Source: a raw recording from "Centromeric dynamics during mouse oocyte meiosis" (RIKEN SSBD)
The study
Confocal time-lapses of mouse oocytes in meiosis, on SUMO, PIAS ligases, Sgo2 and PP2A at centromeres, and on centromeric cohesion.

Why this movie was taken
It is one of a set of recordings of oocytes expressing dominant-negative PIAS tethered to kinetochores through a Rec8 fragment and CENP-C. By its name, the fragment is cleavable here; companion movies use a non-cleavable version (nc). The set apparently allows the two fusions to be compared; this is one cleavable example, not chosen for what it shows. Left panel: fluorescence, a maximum projection of 10 planes 2.6 µm apart; green is mNeonGreen on the fusion (mNeonGreen-PIAS(dn)-Rec8f-CENP-C), magenta is H2B-mCherry (chromosomes). Right panel: transmitted light, middle plane only. 145 frames, about 5.58 min apart, 0 to 803.1 min; field 30 µm, 0.119 µm per pixel. The stage at the first frame is not recorded and no treatment time is given. Projection hides depth. Images are smoothed, with one fixed contrast per channel, so a weak channel can be mostly background; bleaching is uncorrected. Two frames are missing (black). Whole-field jumps are probably the microscope re-centring.
Question the movie was meant to answer (inferred): where is the tethered fusion over time, does its signal change, and how do the chromosomes behave in an oocyte expressing it?

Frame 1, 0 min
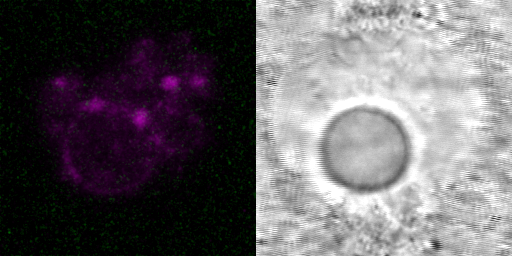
This is a fully grown mouse oocyte still arrested in prophase I. Its nucleus, the germinal vesicle, is intact: the transmitted image shows a smooth, clear nucleoplasm, bounded by granular cytoplasm, around one compact nucleolus about 10 µm across. H2B-mCherry shows uncondensed chromatin, part of it wrapped in an incomplete rim around the nucleolus, with several dense foci that are probably chromocentres, where pericentromeric heterochromatin clusters. The partial rim suggests a configuration at or near "surrounded nucleolus", which in other work goes with competence to resume meiosis.

On resumption, the nuclear envelope breaks down, bivalents condense and a spindle aligns them. At anaphase I, separase cleaves Rec8 cohesin along the arms and homologues part, while Sgo2-PP2A protects centromeric Rec8 so that sister chromatids stay joined until meiosis II.

The experiment tethers dominant-negative PIAS to kinetochores through CENP-C, presumably to block SUMO ligation there. The Rec8 fragment should work as a separase-sensitive link: cutting it would free mNeonGreen-PIAS from CENP-C, so centromeric signal should drop when separase acts.

For now mNeonGreen gives only scattered noise, with no convincing centromeric foci. The fusion may be barely expressed or too dilute to detect, so its localisation cannot yet be judged.

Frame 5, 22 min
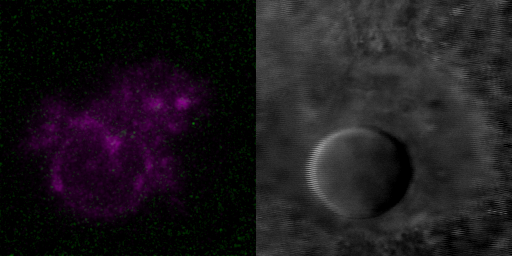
The oocyte remains in the germinal vesicle stage: the nucleolus keeps a sharp, round boundary within clear nucleoplasm, and H2B-mCherry chromatin has not condensed into separate bivalents. The overall dimming of the transmitted image and the changed nucleolar edge are optical, so they are no sign of envelope breakdown.

Chromatin now traces a more continuous rim around the nucleolus, and some dense foci have faded or shifted relative to one another. The nucleus may be turning or moving through the imaged planes, with some real chromatin movement, so I would not call this a change of configuration.

The first hint of the fusion is appearing. From 6 min, faint mNeonGreen specks recur at the chromocentre touching the nucleolus, and more weakly at foci farther away. Repetition at the same chromatin argues against pure noise, and chromocentres are where CENP-C-bound centromeres would be expected to gather. Probably the fusion is being made and is starting to load there, but the signal is barely above background.

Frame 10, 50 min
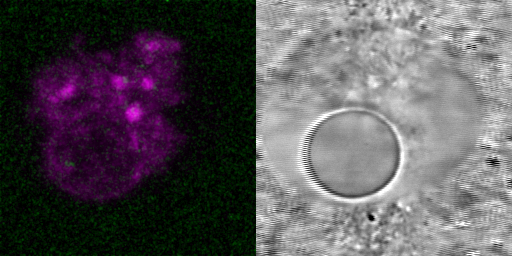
The oocyte stays in prophase arrest: the nucleolus is still round and sharp-edged, and smooth nucleoplasm still meets granular cytoplasm at a clear nuclear boundary. The recovered transmitted contrast supports the earlier reading that the dimming was optical.

Inside this intact nucleus, the chromatin is rearranging. One chromocentre stays beside the nucleolus while others shift relative to it over successive frames, and a cluster on the opposite flank becomes distinct by 45-50 min. Nuclear rotation could explain part of this, but the changing spacing suggests some real chromatin movement, perhaps driven by cytoplasmic actin and microtubule forces that stir the germinal vesicle in other mouse oocytes.

H2B-mCherry brightens gradually, both in the foci and in the surrounding chromatin. Continued synthesis and incorporation of the histone, or a better depth position, would explain this more simply than condensation, since no separate bivalents have appeared. mNeonGreen-PIAS still shows only faint specks at some chromocentres and one near the nucleolus, so fusion loading at centromeres remains tentative.

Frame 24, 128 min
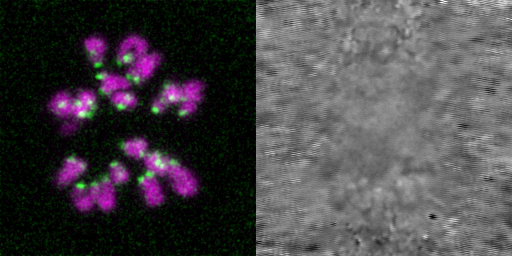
The oocyte has resumed meiosis, and its germinal vesicle broke down between 61 and 73 min. The large nucleolus, intact at 61 min, is shrunken and blurred by 67 min and reduced to a small dark body by 73 min, probably a nucleolar remnant that is gone by about 117 min. The sharp nuclear boundary goes too, although a faint, broken outline lingers around the chromosomes until about 106 min, possibly leftover envelope membrane. CDK1 activation presumably drove both this and condensation. H2B-mCherry chromatin first gathers into a compact mass, resolves into thick, separate bodies by 89-100 min, mostly bivalents, then spreads outward.

mNeonGreen-PIAS appears as faint foci at 73 min, is clear by 78 min and strong by 84-100 min, often at chromosome ends, where telocentric mouse centromeres lie. This shows that the fusion loads at centromeres. The rise follows envelope loss within minutes, so breakdown probably admitted a cytoplasmic pool; compaction could also contribute. Its persistence fits separase still being inactive.

By 117-128 min the chromosomes surround a clear centre, many with centromeres facing inward. This resembles the prometaphase belt around a young spindle described in other mouse oocytes, though microtubules are unlabelled here. Tethered PIAS(dn) has not prevented this early organisation.

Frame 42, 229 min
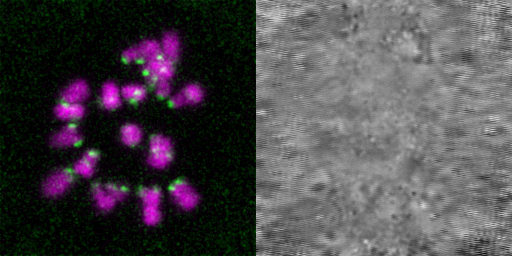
The oocyte remains in prometaphase I: about two and a half hours after germinal vesicle breakdown, its bivalents still surround the presumed spindle and have not gathered into a plate. They drift slowly until about 212 min, many keeping the same neighbours, then rearrange more noticeably. By 229 min chromosomes fill the left flank, leaving a ring with two bodies inside it. The whole assembly may have turned, so part of this could be a new view of the same belt, with the inner bodies lying above or below its centre.

Many outer bivalents keep their centromeres inward and arms outward, as expected if microtubules hold kinetochores while chromokinesins push arms away. In other mouse oocytes, stable biorientation also takes hours, so this is not evidence that PIAS(dn) impairs congression.

mNeonGreen foci persist at centromeres. Some look weaker at 229 min, but depth, orientation or bleaching could explain that. With no homologue separation, nothing suggests separase has cut the linker.

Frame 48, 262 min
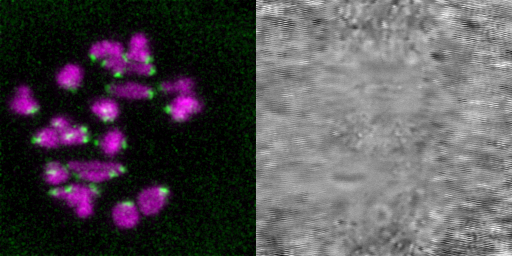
Some bivalents now appear to be coming under tension from opposite sides, as the oocyte works through prometaphase I. From 245 min one stretches into a bar with mNeonGreen-PIAS foci at both ends, and by 257-262 min at least two bars, about 5-6 µm long, lie nearly parallel. This is the layout expected when homologous kinetochores are pulled toward opposite poles while chiasmata and arm cohesion hold the pair together. Their shared direction suggests that the unlabelled spindle is becoming bipolar along that axis, though rotation could also bring bivalents into side view.

Congression is incomplete: several bivalents have moved within the ring, changing neighbours between frames, while peripheral ones still have their centromeres on one side, facing inward.

The centromeric foci are again bright, so the apparent weakening at 229 min was probably depth or orientation, not linker loss. Stretching without homologue separation fits intact cohesion and inactive separase. Tethered PIAS(dn) has not stopped these bivalents from apparently biorienting.

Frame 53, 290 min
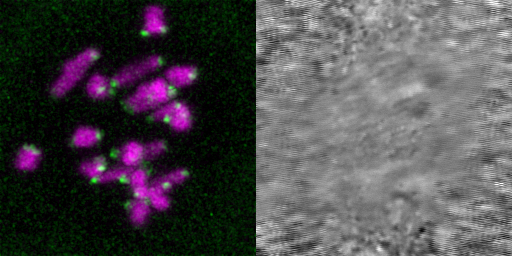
More bivalents are apparently biorienting, and the belt is opening into a loose, still incomplete band across a bipolar spindle. One bivalent near the edge of the group is bent at 273 min, with mNeonGreen-PIAS foci at both ends, then straightens into a bar about 7 µm long by 290 min, as expected when opposing kinetochore pulls are resisted by chiasmata and arm cohesion. On the opposite side of the group, an outlying bivalent with its centromeres facing inward moves in and joins the others by 284 min. Another stays behind toward one pole as the rest gather, so congression is uneven.

The stretched bivalents tilt together from 279 min, as does the faint streaking of the granule-poor spindle region. This strengthens the bipolar-axis reading and suggests that the whole spindle is turning.

A few peripheral bivalents show foci only on their inner side. With arms pushed outward, this view cannot separate biorientation from uneven attachment, but the incomplete band keeps this in prometaphase I. Foci dim on the straightened bar but stay bright elsewhere, favouring depth over linker cleavage; no homologues have separated.

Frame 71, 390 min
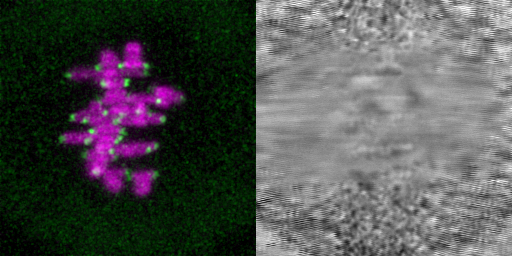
The oocyte is completing most of its congression: bivalents that lay scattered in a loose band now form a broad plate across the spindle, about five hours after germinal vesicle breakdown. A stack of parallel bivalents, mNeonGreen-PIAS foci at opposite ends, forms the core by 307 min, and bivalents from one end of the band close in by 357 min. One is arched at 340 min, then lies as a straight bar about 9 µm long between its centromeres at 363-374 min, as expected when chiasmata and arm cohesion resist bipolar pulling. Streaks in the granule-poor region align with these bars, supporting a settled bipolar axis.

Two bivalents lie together near one pole at 335-351 min. One stays there through 374 min, its foci facing the plate, and is no longer separate at 379 min. They probably congressed, though either could have left the imaged field. By 385 min another bivalent stands out on the opposite side of the plate.

The plate remains uneven, so this is late prometaphase or early metaphase I. Persistent foci and unseparated homologues still give no sign of separase activity, and PIAS(dn) has not blocked congression.

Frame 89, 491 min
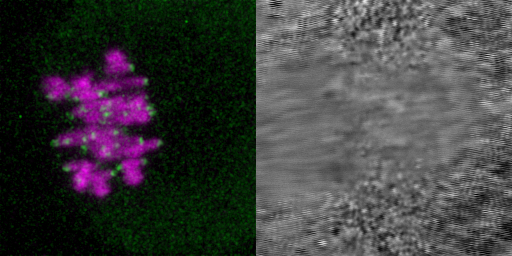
The oocyte is holding in metaphase I, or very late prometaphase I, about seven hours after germinal vesicle breakdown. The plate stays loose because bivalents keep shifting along the spindle: one at its outer edge moves poleward by 424-441 min, falls back toward its neighbours by 474 min, then stands out again by 485 min. Bars with mNeonGreen-PIAS foci at opposite ends still lie parallel to the spindle axis, so chiasmata and arm cohesion are probably resisting the pull.

Several peripheral bivalents carry a focus on each shoulder, with their arms pointing away from the spindle, so they may be bioriented too.

The cytoplasmic mNeonGreen haze fades beyond one pole from about 457 min, while granular cytoplasm closes in behind the other. The spindle is possibly nearing the cortex as the microscope follows it, as expected before polar body extrusion.

Centromeric foci have weakened: their contrast since 402 min runs about a third below its earlier level, while H2B-mCherry holds steady. Homologues remain paired, and companion oocytes with the non-cleavable fusion dim in the same slow way, so bleaching or exchange with the cytoplasm explains this better than separase. This duration is not clearly abnormal.

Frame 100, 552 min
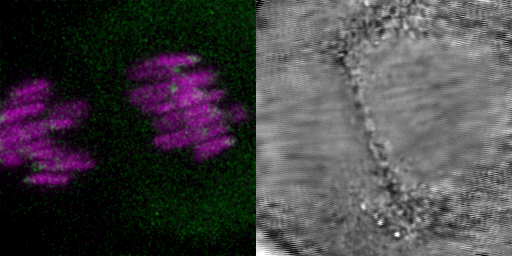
The oocyte has entered anaphase I: its homologues parted between 541 and 547 min, roughly eight hours after germinal vesicle breakdown. The two sets are already about 13 µm apart, centre to centre, at 547 min and at least 17 µm apart at 552 min. Just before, bivalents had closed ranks, and the outlier on the poleward flank lay against the plate by 541 min with homologues still paired. Abrupt, collective separation implies that APC/C activated separase, which cut arm Rec8 and released the chiasmata.

mNeonGreen-PIAS foci weaken as the sets part. They still mark the leading ends of one set at 547 min and are fewer and fainter, but present, in both sets at 552 min. The linker is designed to be cut now, so some loss is expected. H2B-mCherry dims by about a quarter in the same frames, however, and a companion oocyte with the non-cleavable fusion shows a similar dip at anaphase, so depth and fast movement could account for much of it.

No chromosomes lag between the sets, so PIAS(dn) has not prevented segregation. By 552 min a granular line crosses between them, probably an early cleavage furrow. The cell edge appears near one set, supporting the cortical approach; that set probably enters the polar body.

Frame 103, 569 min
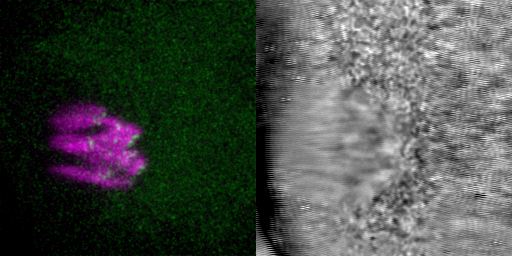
The oocyte is dividing off its first polar body. By 558 min a sharp boundary with deep notches at both ends separates the two homologue sets. The set near the cortex entered the polar body and is out of frame from 563 min, while the set against the granular cytoplasm stays in the oocyte.

The retained set has drawn together from about 14 to 12 µm long, its poleward ends merging while arms trail toward the furrow. Kinetochores pulled toward a focusing pole would produce this late-anaphase shape. The streaked, granule-poor region behind the arms is probably the remaining central spindle.

mNeonGreen-PIAS foci sit at these leading ends throughout 558-569 min, so a good part of the fusion stays on centromeres after separase has acted. They look slightly clearer from 563 min, but H2B-mCherry brightens at the same time, so better depth explains this without reloading. They remain weaker than in metaphase, which partial cleavage would also predict. The brighter cytoplasmic haze may include released PIAS, but the view has also shifted into the oocyte.

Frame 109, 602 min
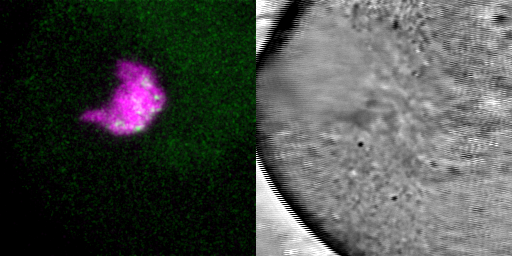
The oocyte is in telophase I, packing its retained chromosomes into one compact mass. At 574 min separate arms still trailed toward the furrow. By 591 min they have mostly shortened and merged, and by 602 min they form a dense crescent about 10 µm long, with one arm still projecting. Its convex side faces the ooplasm and carries most of the mNeonGreen-PIAS foci, so the kinetochores still lead. In other mouse oocytes this compact stage is brief, about 40 minutes, and can include partial decondensation before meiosis II [PMC6680117]; no decondensation is visible here.

The streaks of the presumed central spindle are still present at 591 min and fade by 597-602 min, leaving smooth, granule-poor cytoplasm. Midzone microtubules are probably disassembling or turning away as the group tilts. The oocyte's edge curves more strongly beside this zone, but the polar body is out of frame, so closure of the furrow cannot be judged.

The foci persist at roughly two-thirds of their pre-anaphase contrast, although the chromosomes are now packed and H2B-mCherry is brighter. In two companion oocytes with the non-cleavable fusion, about 80-100% remains at this stage. The difference fits partial cleavage of the linker, but the sample is too small to prove it.

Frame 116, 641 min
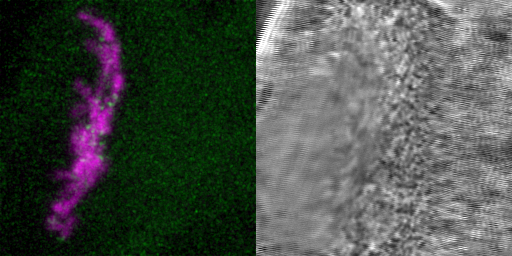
The oocyte is leaving telophase I and reopening its chromosome mass, probably as a meiosis II spindle assembles. The crescent barely changes until 613 min, then extends quickly from about 12 µm at 625 min to about 26 µm at 641 min, with arms projecting from its sides again. H2B-mCherry dims as the mass thins, but no nucleus re-forms, supporting direct passage into meiosis II. CDK1 activity is presumably rising and driving microtubule growth.

By 636-641 min faint streaks return in the granule-poor zone, roughly along the chromosome band. The fading midzone may therefore have given way to a new, lengthening microtubule array that carries chromosomes along it. Rotation may exaggerate the extension, though the emerging arms favour real spreading.

mNeonGreen-PIAS foci separate into smaller points, many on the ooplasmic side, so some fusion still marks centromeres. Sister chromatids cannot be resolved, so this scattering alone does not show whether their centromeric cohesion is intact or lost.

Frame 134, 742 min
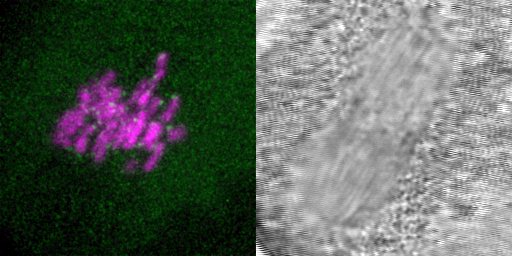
The oocyte has built a bipolar meiosis II spindle, but its chromosomes have not settled into a tight plate. The long band breaks up into scattered chromosomes at 647-664 min, and by 669-675 min most have regrouped midway along a granule-poor, streaked zone, about 26 µm long by 742 min. Wide scattering followed by congression within about 70 minutes is normal for prometaphase II in mouse oocytes [PMC6680117]. Polar body chromosomes are in view beyond a clear boundary at 664-697 min.

Beyond that time, rods still stray along the spindle: at 708 min two lie toward each pole, and by 742 min most lie in the loose group, parallel to its axis. Some rods carry one mNeonGreen-PIAS focus at an end, sometimes poleward, as a single chromatid would if centromeric cohesion were lost early, possibly because PIAS(dn) weakens its protection. Others look like intact sister pairs: at 680 min two rods form an arch, joined at one end. Detached bodies carry on average about 40% of a meiosis I bivalent's H2B signal, between the quarter expected of a chromatid and the half expected of a pair, so their identity is open, and chromosomes cannot be counted.

The foci are close to the noise from 647 to 736 min and slightly clearer at 742 min, so some fusion probably remains at centromeres.

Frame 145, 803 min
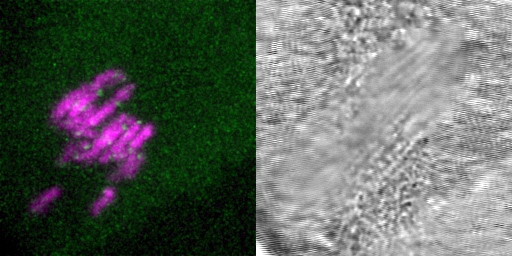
The meiosis II spindle still cannot hold its chromosomes in a stable plate more than four hours after anaphase I. By 753 min rods have left the central group toward both poles, and around 764-781 min several lie well out on each side, with about five separate bodies at 770 min. Most are back by 803 min, leaving a compact group of parallel rods and two stragglers toward one pole. This two-way scatter and return, without two sets parting, is not anaphase II; the streaked spindle stays bipolar, so its collapse is not the cause.

Other mouse oocytes finish congression by about two and a half hours after anaphase I [PMC6680117], so ordinary slow prometaphase II is unlikely. Single chromatids freed by partial Rec8 loss do scatter and often return to the equator [PMC9858517], so premature loss of centromeric cohesion, perhaps from weakened Sgo2-PP2A protection under PIAS(dn), is a good candidate. It is not established: at 781 min some outlying bodies are two rods end to end, one with a focus at the junction, as expected of sisters still joined. Poorly corrected attachments of intact pairs could therefore produce the same straying, and this movie has no control.

Small mNeonGreen-PIAS foci persist in the group, some at rod ends, so some fusion remains on centromeres after separase acted.

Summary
Cohesin holds meiotic chromosomes together: separase cuts it along the arms at anaphase I, while protected centromeric cohesin should keep sister chromatids joined until anaphase II. The oocyte began in prophase I, with an intact germinal vesicle and partly nucleolus-associated chromatin. The germinal vesicle broke down between 61 and 73 min, chromosomes condensed, and mNeonGreen-PIAS appeared at centromeres within minutes. Bivalents formed a belt around the presumed spindle by 128 min, began stretching between opposite centromeres from 245 min, and formed a broad, loose plate by 390 min. Homologues separated abruptly between 541 and 547 min, presumably when APC/C activated separase, and a boundary divided off the polar body by 558 min. The retained chromosomes clumped by 602 min, spread out by 641 min without re-forming a nucleus, and occupied a bipolar meiosis II spindle by 675 min. They then strayed toward both poles and partly returned, never holding a tight plate through 803 min.

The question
The movie answers this partly. Location is clear: mNeonGreen-PIAS is barely detectable at 0 min and marks centromeres from 73-78 min onward. The foci weaken slowly through metaphase I, dip as homologues part, and stay at about two-thirds of their pre-anaphase contrast in telophase; they never vanish. Non-cleavable companions also fade before anaphase and one dips at it, so neither change proves cleavage. Two of them keep about 80-100% in telophase, which supports partial cleavage here, but by meiosis II the fusions look alike. Chromosomes congress and homologues segregate without visible laggards, but stray repeatedly in meiosis II (708-803 min). Early loss of centromeric cohesion is plausible, but chromatids cannot be counted. All available companions carry PIAS(dn), so none can attribute the straying to it.

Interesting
1. Meiosis II chromosomes shuttle along an intact bipolar spindle long after congression normally ends [PMC6680117], and two bodies remain outlying at 803 min. Detached bodies average about 40% of a bivalent's H2B signal, between a single chromatid and a sister pair. The straying is clear; its cause is not. One cleavable and one non-cleavable companion also scatter, while two non-cleavable ones mostly hold a plate, so it does not simply follow the linker. Chromosome spreads with centromere staining, alongside oocytes expressing active PIAS or an untethered fusion, would test it.

2. Centromeric fusion survives anaphase I. Some may escape cleavage, and newly made fusion may reload; the apparent loss and recovery at 547-569 min tracks H2B brightness and is probably mostly optical. Full-depth quantification in many oocytes of both fusions and a photoconvertible tag would separate retention from reloading.

3. The compact mass extends from about 12 to 26 µm between 625 and 641 min, as streaks return beside it. Growing meiosis II microtubules may carry chromosomes outward before they regroup. Chromosomes up to 15 µm from the centre are seen in normal prometaphase II [PMC6680117], so this spread need not signal weak attachment; tubulin and kinetochore labels in 3D would show what moves them.

